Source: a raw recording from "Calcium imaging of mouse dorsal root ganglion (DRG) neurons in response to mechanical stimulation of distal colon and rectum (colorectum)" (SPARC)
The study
The authors image whole mouse DRGs ex vivo, still connected to the colorectum, while stimulating it mechanically (distension, mucosal shear) and then chemically, to characterise colorectal sensory neurons and map their positions in thoracolumbar and lumbosacral ganglia.

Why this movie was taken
It is one of many recordings across mice, ganglia and stimuli, not selected for its content. It shows the L6 DRG of a 16-week female (zymosan group; treatment details not given). VGLUT2 sensory neurons express GCaMP6f (brighter when calcium rises); only a small share of a ganglion's neurons serve the colon. The stimulus, inferred from the file name, is probably graded distension (15 to 60 mmHg); onset times are not recorded. Top: widefield fluorescence, reduced in size. Bottom: same field, aligned, local rise over baseline relative to surroundings (black none, white 11%), lightly smoothed; it hides field-wide changes, and focus shifts, movement or debris can light it up. Rings or crescents there when tissue shifts are probably dust. 175 frames, one in 12 kept, about 0 to 35 s (timing inferred from this mouse's other recordings); brief events can be missed. Scale unknown.

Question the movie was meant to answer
Do any neurons in this ganglion change their calcium signal during the recording, and if so where, when and with what time course?

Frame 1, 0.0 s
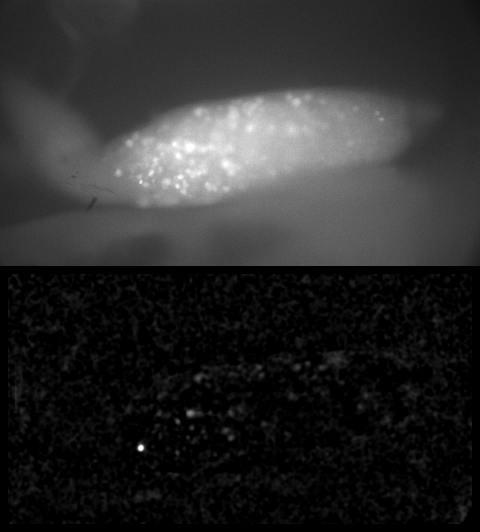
This L6 ganglion houses the cell bodies of sensory neurons whose axons split, one branch running out to the periphery and the other to the spinal cord. Distending the colorectum stretches afferent endings in its wall and opens mechanosensitive channels. If spikes travel back and invade the soma, voltage-gated calcium channels open and GCaMP6f brightens, typically rising fast and decaying over a second or more as calcium is pumped out. L6 supplies colorectal afferents through the pelvic nerve, but most of its neurons serve other targets, so probably only a few cells should answer distension.

At the start the ganglion is mostly quiet. The many round somata, densest toward the end that narrows into a thick nerve or root, show resting GCaMP6f fluorescence, which reflects expression, depth and resting calcium rather than firing; deeper cells blur into the haze. One small soma-like spot near that end already stands well above its own baseline. It could be a neuron with ongoing activity, or one recovering from an earlier discharge, though a speck of debris is not excluded. Several neighbours and cells along the upper margin are only faintly raised, perhaps from slight bleaching or a focus difference. With no stimulus time recorded, none of this can yet be attributed to distension.

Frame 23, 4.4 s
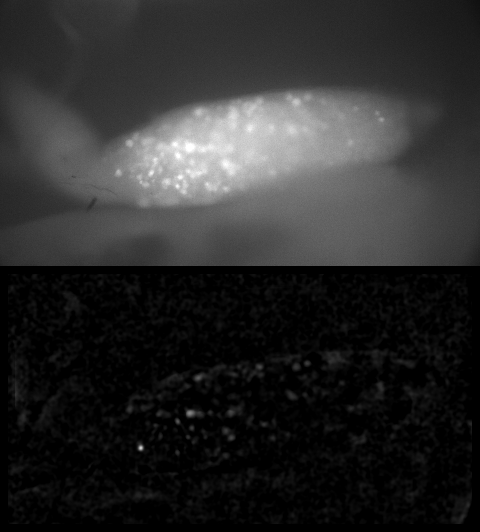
The one raised neuron, near the ganglion's narrow end, is losing calcium. Its fluorescence is about 23% above its quiet level at 0 s, 19% at 2 s and 11% at 4.4 s, so it still holds roughly half its excess although by then it is hard to pick out by eye among its neighbours. It fades in place without drifting, and nearby somata do not fall with it, which favours a neuron recovering from discharge before the recording over debris, bleaching or a field-wide focus change. The map tops out at 11%, so it hides the early part of this fall.

In DRG somata GCaMP6f usually returns to baseline within 1 to 2 s (PMC6513768), so this decay is slow. It also steepens slightly after 2 s, whereas simple clearance should slow as calcium drops, so firing that tapers off is a little more likely than pumps, ER and mitochondria clearing one large load. These frames cannot settle it.

No other neuron clearly switches on: the faintly raised cells hold steady. The streak along the adjoining nerve from 0.8 s probably reflects slight tissue movement, and it does not identify a stimulus.

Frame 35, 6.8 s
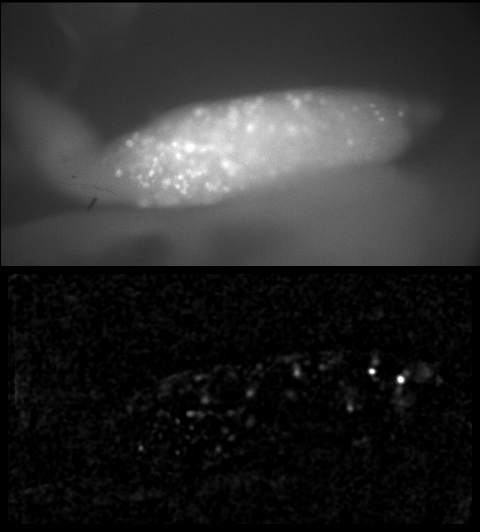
Two neurons at the end of the ganglion away from the thick nerve load with calcium almost together. Neither stands out at 5.2 s; both are faintly raised at 5.6 s, strong by 6.0 s and still high at 6.8 s, and in fluorescence they appear as new bright somata, about 23% and 19% above rest. Two resting-bright neighbours beside them stay within 1% of their level, which argues against a focus change. Probably action potentials are invading these somata and opening voltage-gated calcium channels. Both level off by about 6.5 s, which suggests continued firing.

The tissue moves as they start, with streaks along the nerve at 5.2 s and a small image shift from 5.4 s that persists. Distension tugging on the attached preparation could explain both movement and near-synchronous onset, making these candidate colorectal mechanosensors, but the stimulus is unconfirmed. Weaker somata join. One in the half toward the nerve gives a small transient that begins slightly before the shift and peaks near 5.7 s at about 5%, so it may not share the drive; one along the upper margin reaches about 7% near 6.4 s and then declines, as a rapidly adapting cell would. The earlier neuron meanwhile falls to about 4%, so it does not join this response.

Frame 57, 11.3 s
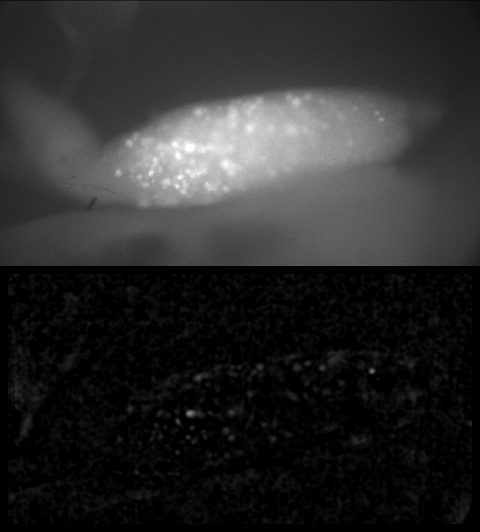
The responding neurons unload their calcium together once the tissue moves back, while a third joins late. The outermost soma starts to sag from about 8.2 s, as a slowly adapting cell might, while its partner stays nearly level. At about 10 s the ganglion shifts back toward its rest position, and over the next second all the loaded cells drop steeply; by 11.3 s the outermost is nearly at baseline and its partner keeps a faint trace. Their resting-bright neighbours remain visible, so a focus change is unlikely. Spiking that slows during a held stimulus and stops on its release, leaving pumps and stores to clear the calcium, would fit, though no stimulus record confirms it.

A third soma along the upper margin rises from about 6.5 s, peaks near 8.9 s at about 11%, below the others, and falls with them after 10 s. If distension is the cause, its delay could reflect a higher threshold or weaker drive. A mid-ganglion soma in the half toward the nerve follows a similar course at about 7%, peaking near 8 s, so the response is not confined to the far end. A deeper cell in the far half also fades, though its smeared signal may partly be movement. A resting-bright soma near the thick nerve stays modestly raised on the map without a clear transient.

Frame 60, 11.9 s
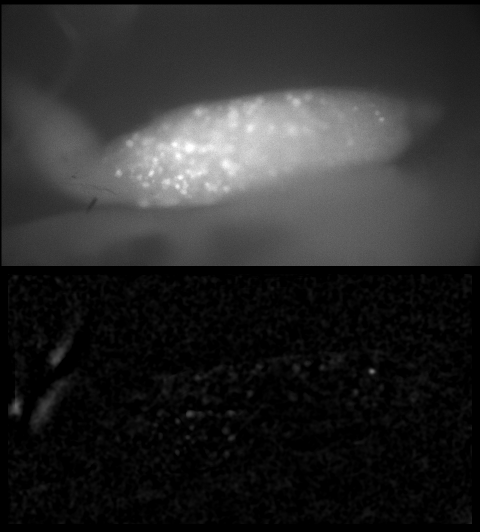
The attached nerve shifts again, but no new neuron clearly loads with calcium. Paired streaks along the thick nerve, with dark flanks, appear at 11.7 s and persist at 11.9 s as the whole ganglion is displaced slightly, so this is tissue movement and not axonal calcium. The ganglion moves away from its rest position in the same direction as near 5.4 s, the opposite of its return at about 10 s. A fresh pull from the colorectum, perhaps another distension, is therefore more plausible than a release, but handling would look the same.

The modestly raised soma near the thick nerve dims at 11.9 s, together with many neighbours and cells along the upper margin. Such simultaneous loss across unrelated cells fits a change of focus or position better than shared calcium clearance, so part of its earlier elevation was probably optical. The longer-lasting member of the responding pair keeps its faint signal despite the shift, which suggests slow clearance or residual firing; its slight brightening at 11.9 s is too small to call a new discharge.

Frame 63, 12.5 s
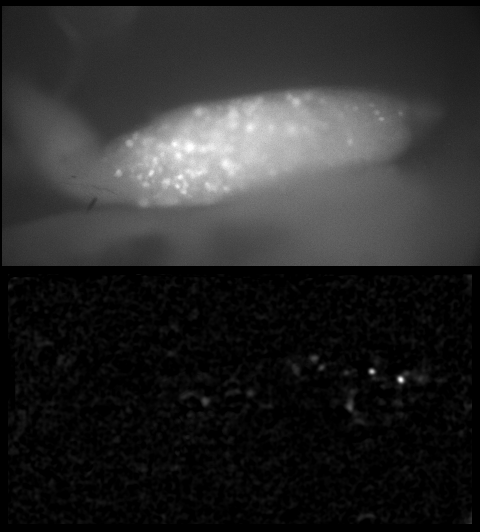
The same two neurons at the end away from the thick nerve load with calcium again, which probably marks a second burst of spikes. The inner one is already climbing at 11.9 s and strengthens by 12.1 s. The outermost, nearly at baseline before, appears at 12.1 s and is the stronger by 12.5 s, standing out again as a bright soma in fluorescence. The inner cell's small rise at 11.9 s, which I hesitated to call a discharge, now looks like the start of this one.

Their resting-bright neighbours again do not rise with them. As near 5 s, the tissue shifts at onset and is then held displaced, this time roughly twice as far, so a repeated and stronger mechanical pull is a better candidate, though still unconfirmed. Responding again so soon suggests the earlier decline left neither cell unable to fire.

A few upper-margin somata rise weakly and may be recruited. The deeper smeared signal and the arc beside a mid-ganglion soma appear with the shift and are probably partly movement.

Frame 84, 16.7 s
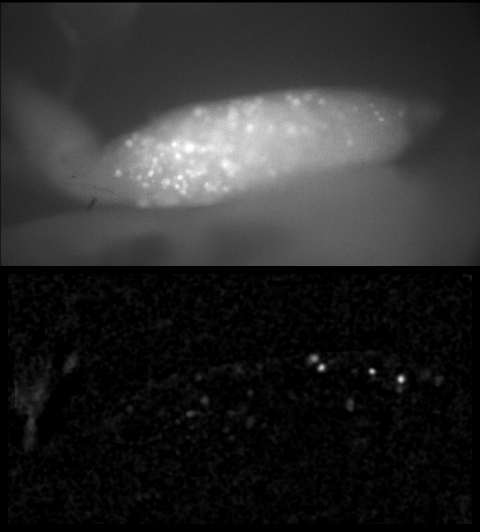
Two neurons side by side along the upper margin build up calcium and join the pair at the end away from the thick nerve. The larger signal is new: it was almost silent in the first response, strengthens by 13.3 s and is strong by 15.3 s. Its smaller neighbour is the late third responder of the first episode; it again climbs gradually and at 16.7 s stands out as a soma in fluorescence. Their slower climb fits weaker or later spike trains accumulating calcium. A cell recruited only by the larger pull would be expected to have a higher-threshold ending.

The original pair stays loaded for over 4 s, with the outermost dimming slightly, so firing probably continues at a reduced rate. If distension is the cause, it has been held and these cells adapt slowly.

At 16.7 s the ganglion swings most of the way back to its rest position, as it did at about 10 s. The mid-ganglion arcs vanish with it, confirming they were not neuronal, while all four somata keep their signal, the outermost already a little dimmer. The deeper smeared signal shrinks, so it remains ambiguous.

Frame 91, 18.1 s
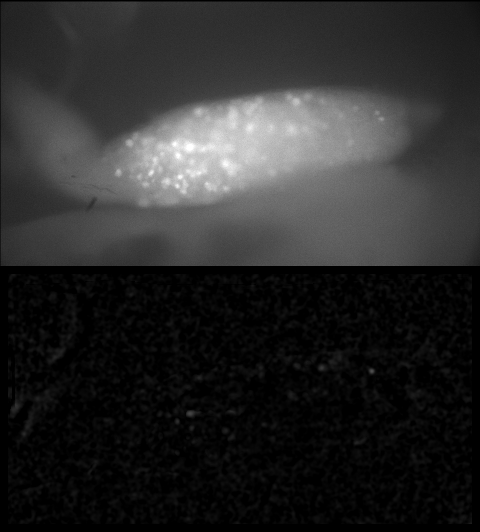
All four responding neurons now unload their calcium together, which suggests a drive they share has ended. Each is already dimmer at 16.9 s, just after the ganglion sprang back. The outermost falls steeply and is gone by 17.7 s; the larger upper-margin soma fades about as fast. Its neighbour and the inner cell of the original pair decline more gradually, leaving faint traces at 18.1 s. The resting-bright neighbours stay visible in fluorescence while the responders disappear, so defocus is unlikely to explain the loss.

The common start repeats the steep fall after the tissue moved back near 10 s, and fits spiking stopping in all four at once better than separate adaptation. Release of a distension, letting the nerve relax, is a plausible cause, though unconfirmed. The different tails probably reflect calcium load, clearance or a few residual spikes.

The deeper smeared signal fades with them, making a deep responding soma more likely. The faint dimming across many cells at 18.1 s is probably optical.

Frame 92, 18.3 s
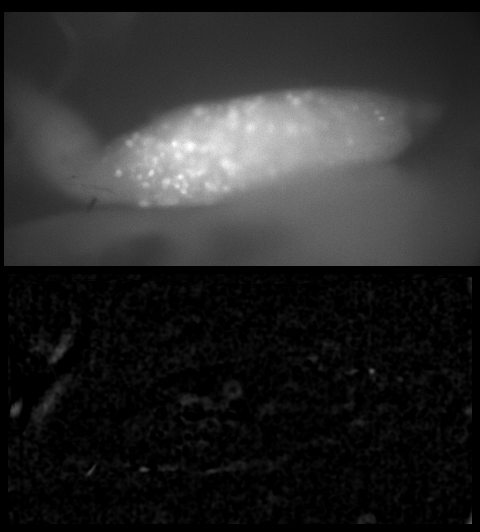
The ganglion is being pulled again, and no new neuron clearly loads with calcium. The whole tissue jumps further than in the preceding frame: the attached nerve lights up in streaks with dark flanks, and a line appears along the ganglion's lower margin. Axonal calcium would not outline tissue borders like this, so this is displacement, probably with some focus change.

The modestly raised somata near the thick nerve vanish within 0.2 s, leaving patches and dark-centred rings. Calcium clearance reported by GCaMP6f should be slower, so this loss is mostly optical. The upper-margin traces are too distorted to follow, while the inner cell of the original pair keeps a faint signal through the jump, consistent with slow clearance or a few residual spikes.

Direction helps with the reading. The ganglion moves away from rest, as at both earlier onsets and further each time, whereas the movements near 10 and 16.7 s were returns that preceded the declines. A new, stronger pull is therefore more likely than a release, although handling could look the same.

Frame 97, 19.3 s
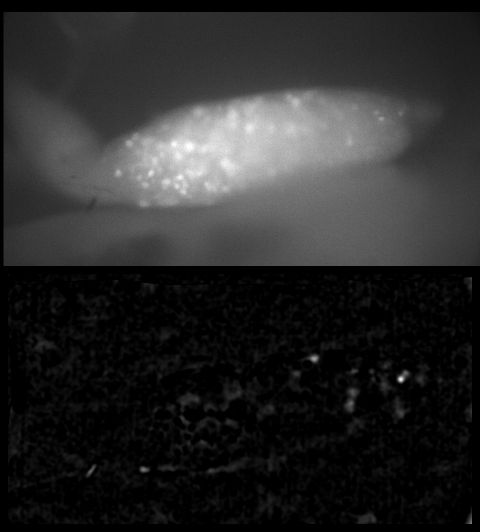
The outermost neuron at the end away from the thick nerve loads with calcium for a third time, so its ending or axon has probably begun firing again about a second after the shared decline. Its soma appears at 18.5 s, climbs steeply to 18.9 s, and by 19.3 s stands out again in fluorescence, where it was absent at 18.3 s. The larger upper-margin soma follows more gradually, repeating its slower recruitment.

The deeper smeared signal rises over the same interval, with a blurred soma now discernible in fluorescence. That third parallel rise strengthens the case for one or two deep responders, scattered by overlying tissue.

The nerve streaks fade by 18.9 s while these signals keep growing, so displacement alone does not explain them. Each large discharge of the outermost cell has now followed a pull, making repeated mechanical stimulation more likely, though unconfirmed. The trace I followed as the inner cell has dimmed and has not clearly rejoined. Mid-ganglion rings and the lower-margin line are residual displacement.

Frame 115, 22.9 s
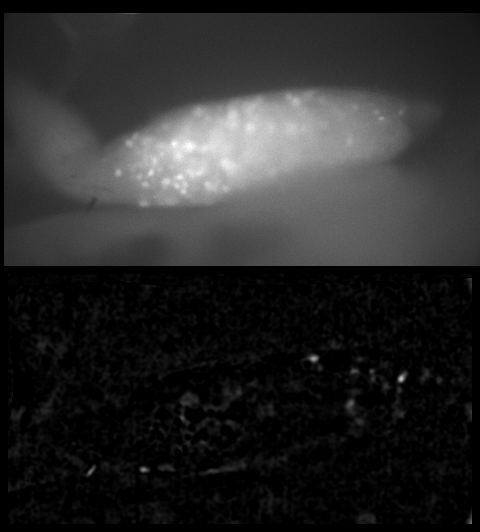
Sustained discharge probably keeps the reactivated neurons loaded with calcium. The outermost soma, at the end away from the thick nerve, stays well above baseline through 22.9 s, about four seconds after its rise, apart from a dip near 21.1 s that recovers by 21.7 s. A second, fainter spot just outward of it rises too, probably another small neuron recruited by the larger pull. The larger upper-margin soma holds almost level, and the deep blurred signal persists with only slight dimming. If a distension is being held, these cells are adapting slowly, as in the second response. Earlier, their signals fell within about a second or two, so slow clearance alone is a less likely explanation.

Two weak signals beside the resting-bright neighbours grow from about 20.5 s, peak near 21.1 to 21.9 s and fade by 22.9 s. One lies exactly on the inner cell of the original pair, whose soma faintly reappears in fluorescence at about 8% above rest, so this is probably a brief, late discharge of that cell. The other is blurred and flanks a dark centre, and small movement explains it at least as well. The smaller upper-margin soma sits in a defocused, dark-centred patch, so its silence here cannot be trusted.

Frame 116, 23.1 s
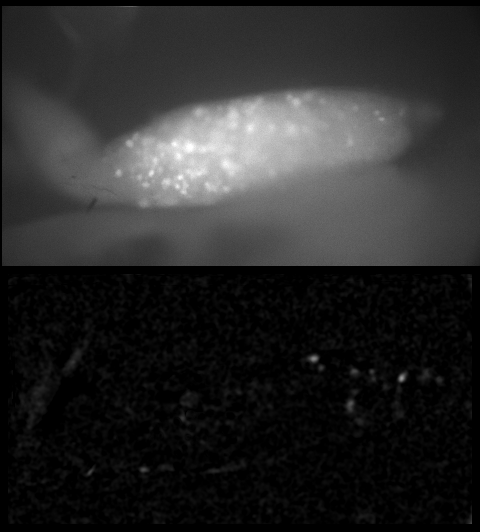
The ganglion springs back part of the way toward its rest position, while the reactivated neurons still hold most of their calcium. A streak with a dark flank appears along the thick nerve within 0.2 s, and the mid-ganglion rings and lower-margin line fade at the same moment. Those rings and that line were therefore displacement, as I suspected, along with the compact spot at the lower margin that dims with them.

The larger upper-margin soma and the deep blurred signal barely change through the shift, as expected if they report real calcium. The outermost soma is somewhat dimmer in fluorescence and on the map, which could be the first sign of slowing discharge or just a slight focus change; one frame cannot decide.

The pattern resembles 10 and 16.7 s, when the tissue also moved back just before the responders unloaded together. Release of a held distension is thus a reasonable guess, though the stimulus remains unconfirmed.

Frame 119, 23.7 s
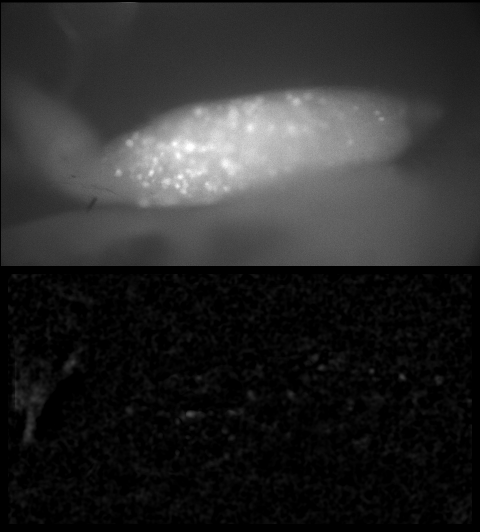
The reactivated neurons now unload their calcium together, so the drive behind this third response has probably ended. The outermost soma, already dimmer at 23.1 s, falls through 23.3 and 23.5 s to a faint trace at 23.7 s and no longer stands out in fluorescence. The larger upper-margin soma and the deep blurred signal fade over the same half second. The smaller upper-margin soma, back in focus, shows a weak trace of about 3% that also fades, so it may have been loaded out of sight during the pull. The resting-bright neighbours stay crisp, so defocus is an unlikely explanation, and the dimming at 23.1 s now looks like the start of this decline.

As near 10 and 17 s, the shared fall follows the tissue's return toward rest. Three such sequences strengthen the case for release of a held stimulus, with spiking stopping and pumps clearing the calcium, though no stimulus record confirms it.

The nerve streaks persist, and weak spots appear abruptly on several resting-bright mid-ganglion somata at 23.3 to 23.5 s. A thin, sideways-stretched shape in the strongest suggests movement and not new firing.

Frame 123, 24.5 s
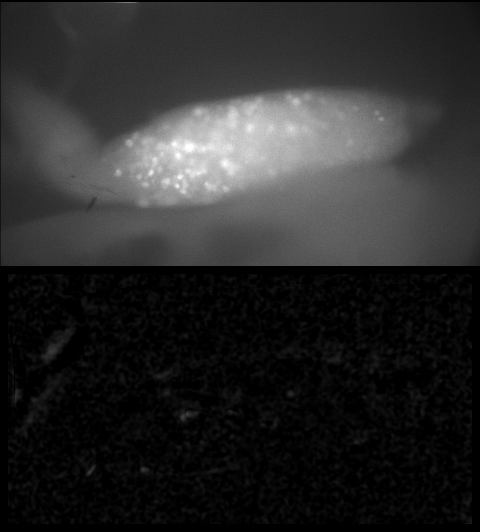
The responding neurons finish clearing their calcium, and the ganglion is briefly quiet before the tissue is pulled again. The last faint traces in the somata at the end away from the thick nerve merge into the background by about 24.1 s, and the upper-margin pair leaves only a weak blur. No cell switches on, so these neurons probably need an external drive to discharge and do not keep firing once it ends.

At 24.5 s the nerve streaks change shape abruptly and the line and compact spot along the lower margin return. A dark fibre beside the nerve, which carries no GCaMP6f, lights up on the map too, so this is displacement. The weak mid-ganglion spots, steady until 24.3 s, mostly fade or change shape in the same step, supporting my view that they were movement. The lower-margin line also appeared at 18.3 s, just before the third response, so a new stimulus may be starting, but no neuron has yet answered.

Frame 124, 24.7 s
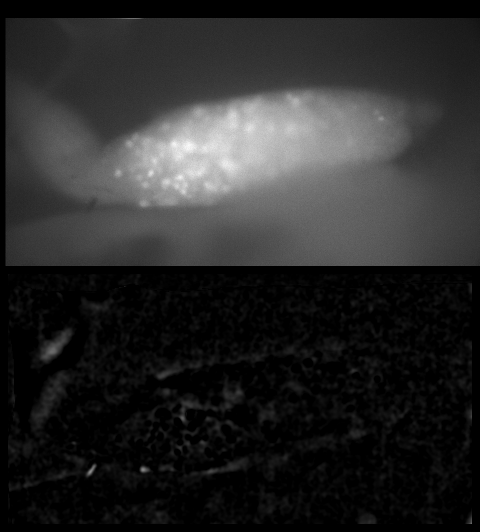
The ganglion is being pulled hard, and no neuron can be shown to load with calcium. Within 0.2 s the whole tissue jumps well beyond its position at 24.5 s. The somata soften in fluorescence, and on the map many turn into dark centres with faintly raised gaps between them. So many unrelated neurons could not clear their calcium this fast, so this is defocus or motion blur spreading each soma's light into its surroundings. The nerve streaks and the lines along both ganglion margins strengthen in the same step, as expected from displacement.

The compact spot at the lower margin also brightens and now coincides with a distinct soma. Because it has come and gone with the pulls, that cell is probably moving into better focus and not firing.

The jump resembles the one at 18.3 s, when the outermost neuron began loading within about 0.2 s. The previously responding somata show no clear rise yet, though a small one could be hidden in this blur. A new distension is possible but unconfirmed.

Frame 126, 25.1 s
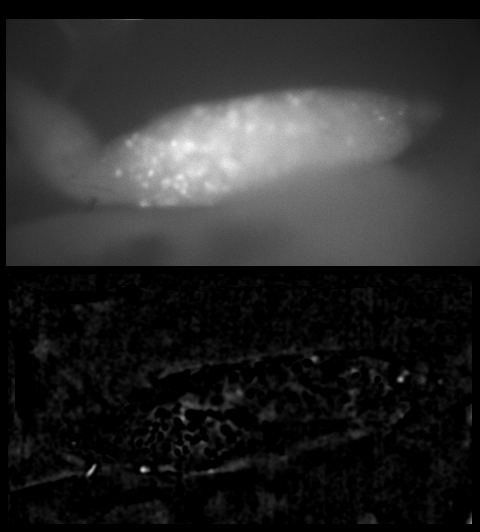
The outermost neuron, at the end away from the thick nerve, begins loading with calcium for a fourth time, so spikes are probably invading its soma again. It is undetectable at 24.7 s, faint at 24.9 s and clearly raised at 25.1 s, when it also reappears as a small soma in fluorescence. Its resting-bright neighbours look softer and stay dark-centred on the map, so better focus is an unlikely cause. A soma along the upper margin, probably the larger earlier responder, brightens in parallel, though the displaced tissue edge beside it makes that less certain.

The nerve streaks fade while both signals grow, because the tissue has stopped moving: it is held farther from rest than in any earlier response, and the lower-margin spot, the line there and the dark-centred somata persist. Onset within about half a second of a pull repeats the earlier sequence, and each pull has been larger than the last, which strengthens the case for graded, held distension, still unconfirmed. The inner cell of the original pair and the deep signal have not clearly joined.

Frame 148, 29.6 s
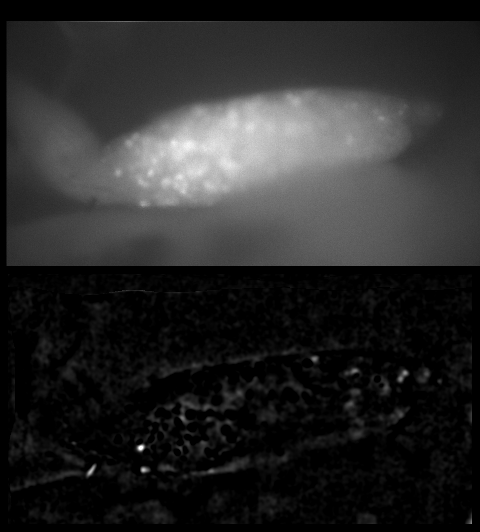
A neuron at the ganglion's narrow end, near the thick nerve, loads with calcium about two and a half to three seconds after the others, so spikes have probably begun invading its soma. It is barely detectable at 27.4 s, clear by 28.0 s and strong by 28.8 s, and it holds to 29.6 s. The nerve streak, lower-margin spot and dark-centred somata stay nearly constant meanwhile, so displacement is an unlikely cause. It lies where the cell already raised at the start lay. If a distension is being held, its delay could mean a higher threshold; spontaneous firing or drive from another organ is also possible.

At the opposite end, the outermost soma peaks near 25.9 s at about 20%, then weakens but stays raised, suggesting slower continued firing. The fainter spot just outward of it does the reverse, growing until it outshines the outermost by 29.4 s. Opposite time courses favour a separate, later-firing neuron over a focus change. The larger upper-margin soma holds steady. The deep signal rises by about 26 s over a blurred soma and then holds or sags slightly. Weaker patches around it also strengthen, but scatter and displacement make them uncertain.

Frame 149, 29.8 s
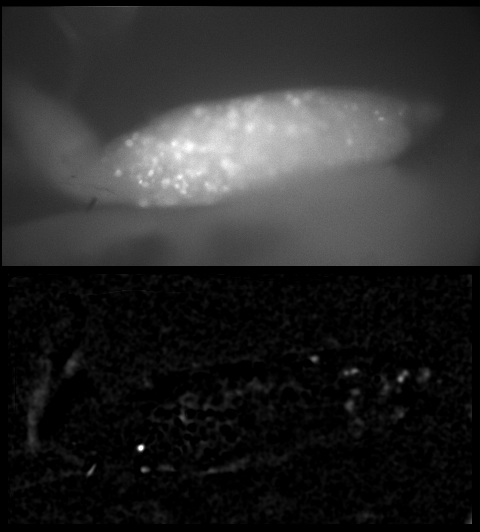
The ganglion springs back toward its baseline position and focus, while the responding neurons keep their calcium. Within 0.2 s the whole tissue jumps, somata sharpen in fluorescence, and most dark-centred cells on the map fill in as the margin lines and lower-margin spot weaken. Those patterns were therefore largely displacement and defocus. The broad new bands along the thick nerve have a dark gap between them, so they are its shifted edges and not axonal calcium.

The neuron near the thick nerve stays strongly raised and becomes a more compact, round soma. Its survival through the jump, while the spot beside it dims, strengthens the case for real calcium loading. The outermost soma, the upper-margin signals and the deep signal also persist, so no shared unloading has begun, though the fainter spot beside the outermost has already dropped.

Similar returns near 10, 16.7 and 23.1 s came just before the responders unloaded together, so release of a held distension is plausible here too, still unconfirmed.

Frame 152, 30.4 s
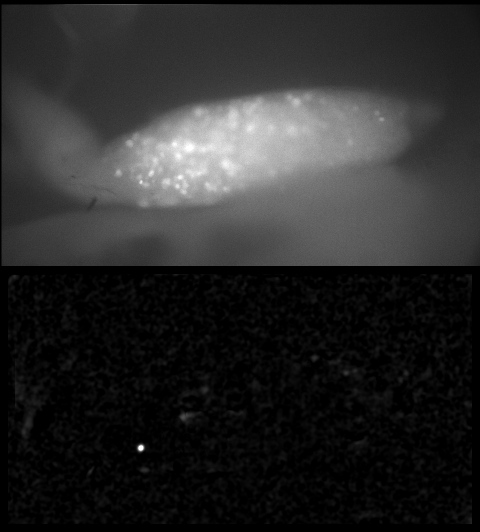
The responding neurons in the half away from the thick nerve unload calcium together, while the neuron near the nerve stays loaded, so the two no longer share a time course. The outermost soma, the fainter spot beside it, the upper-margin signals and the deep signal dim at each step from 29.8 s to faint traces at 30.4 s, and the outermost cell no longer stands out in fluorescence beside its still-crisp resting-bright neighbours. Displacement eases over the same interval and may exaggerate the weaker losses. This is the fourth shared decline just after the tissue returned toward rest, which strengthens the case for release of a held distension, still unconfirmed.

The neuron near the nerve remains a compact, bright soma and is still brightening slightly in fluorescence, from about 21% to 24% above its quiet level, so its firing probably continues; part of the gain may be returning focus. Its late onset and its rise while the others fall make a simple high-threshold distension response less likely. Spontaneous firing or another drive is plausible. The lower-margin spot fades with the displacement, as expected; a weak mid-ganglion smear is probably residual movement.

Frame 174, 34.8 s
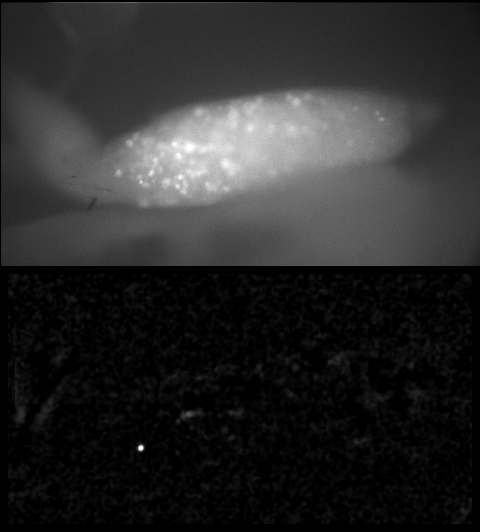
A single neuron near the thick nerve stays loaded to about 32 s and then begins to lose its calcium, while the neurons in the other half finish clearing theirs and fall silent. Their last faint traces, along the upper margin and at the far end, are lost in the background by about 31 s, and none reloads.

The persistent soma remains compact and in place. Its fluorescence peaks at about 26 to 28% above its quiet level near 32 s and falls steadily to about 18% by 34.8 s, a decline that the map's ceiling hides except for a slight shrinking of the spot. Rising for two seconds after the others began to fall means it was still firing then; the slow fall afterwards resembles its decay at the start of the recording and fits firing that tapers off, slow clearance or both. Spontaneous activity or a separate drive is therefore more likely than simple distension coding.

The nerve-edge streaks come and go, nearly vanishing at 34.0 s and returning at 34.8 s, without any neuron answering, so small shifts of the tissue do not themselves excite these cells. The steady mid-ganglion smear shows no transient and is probably residual displacement.

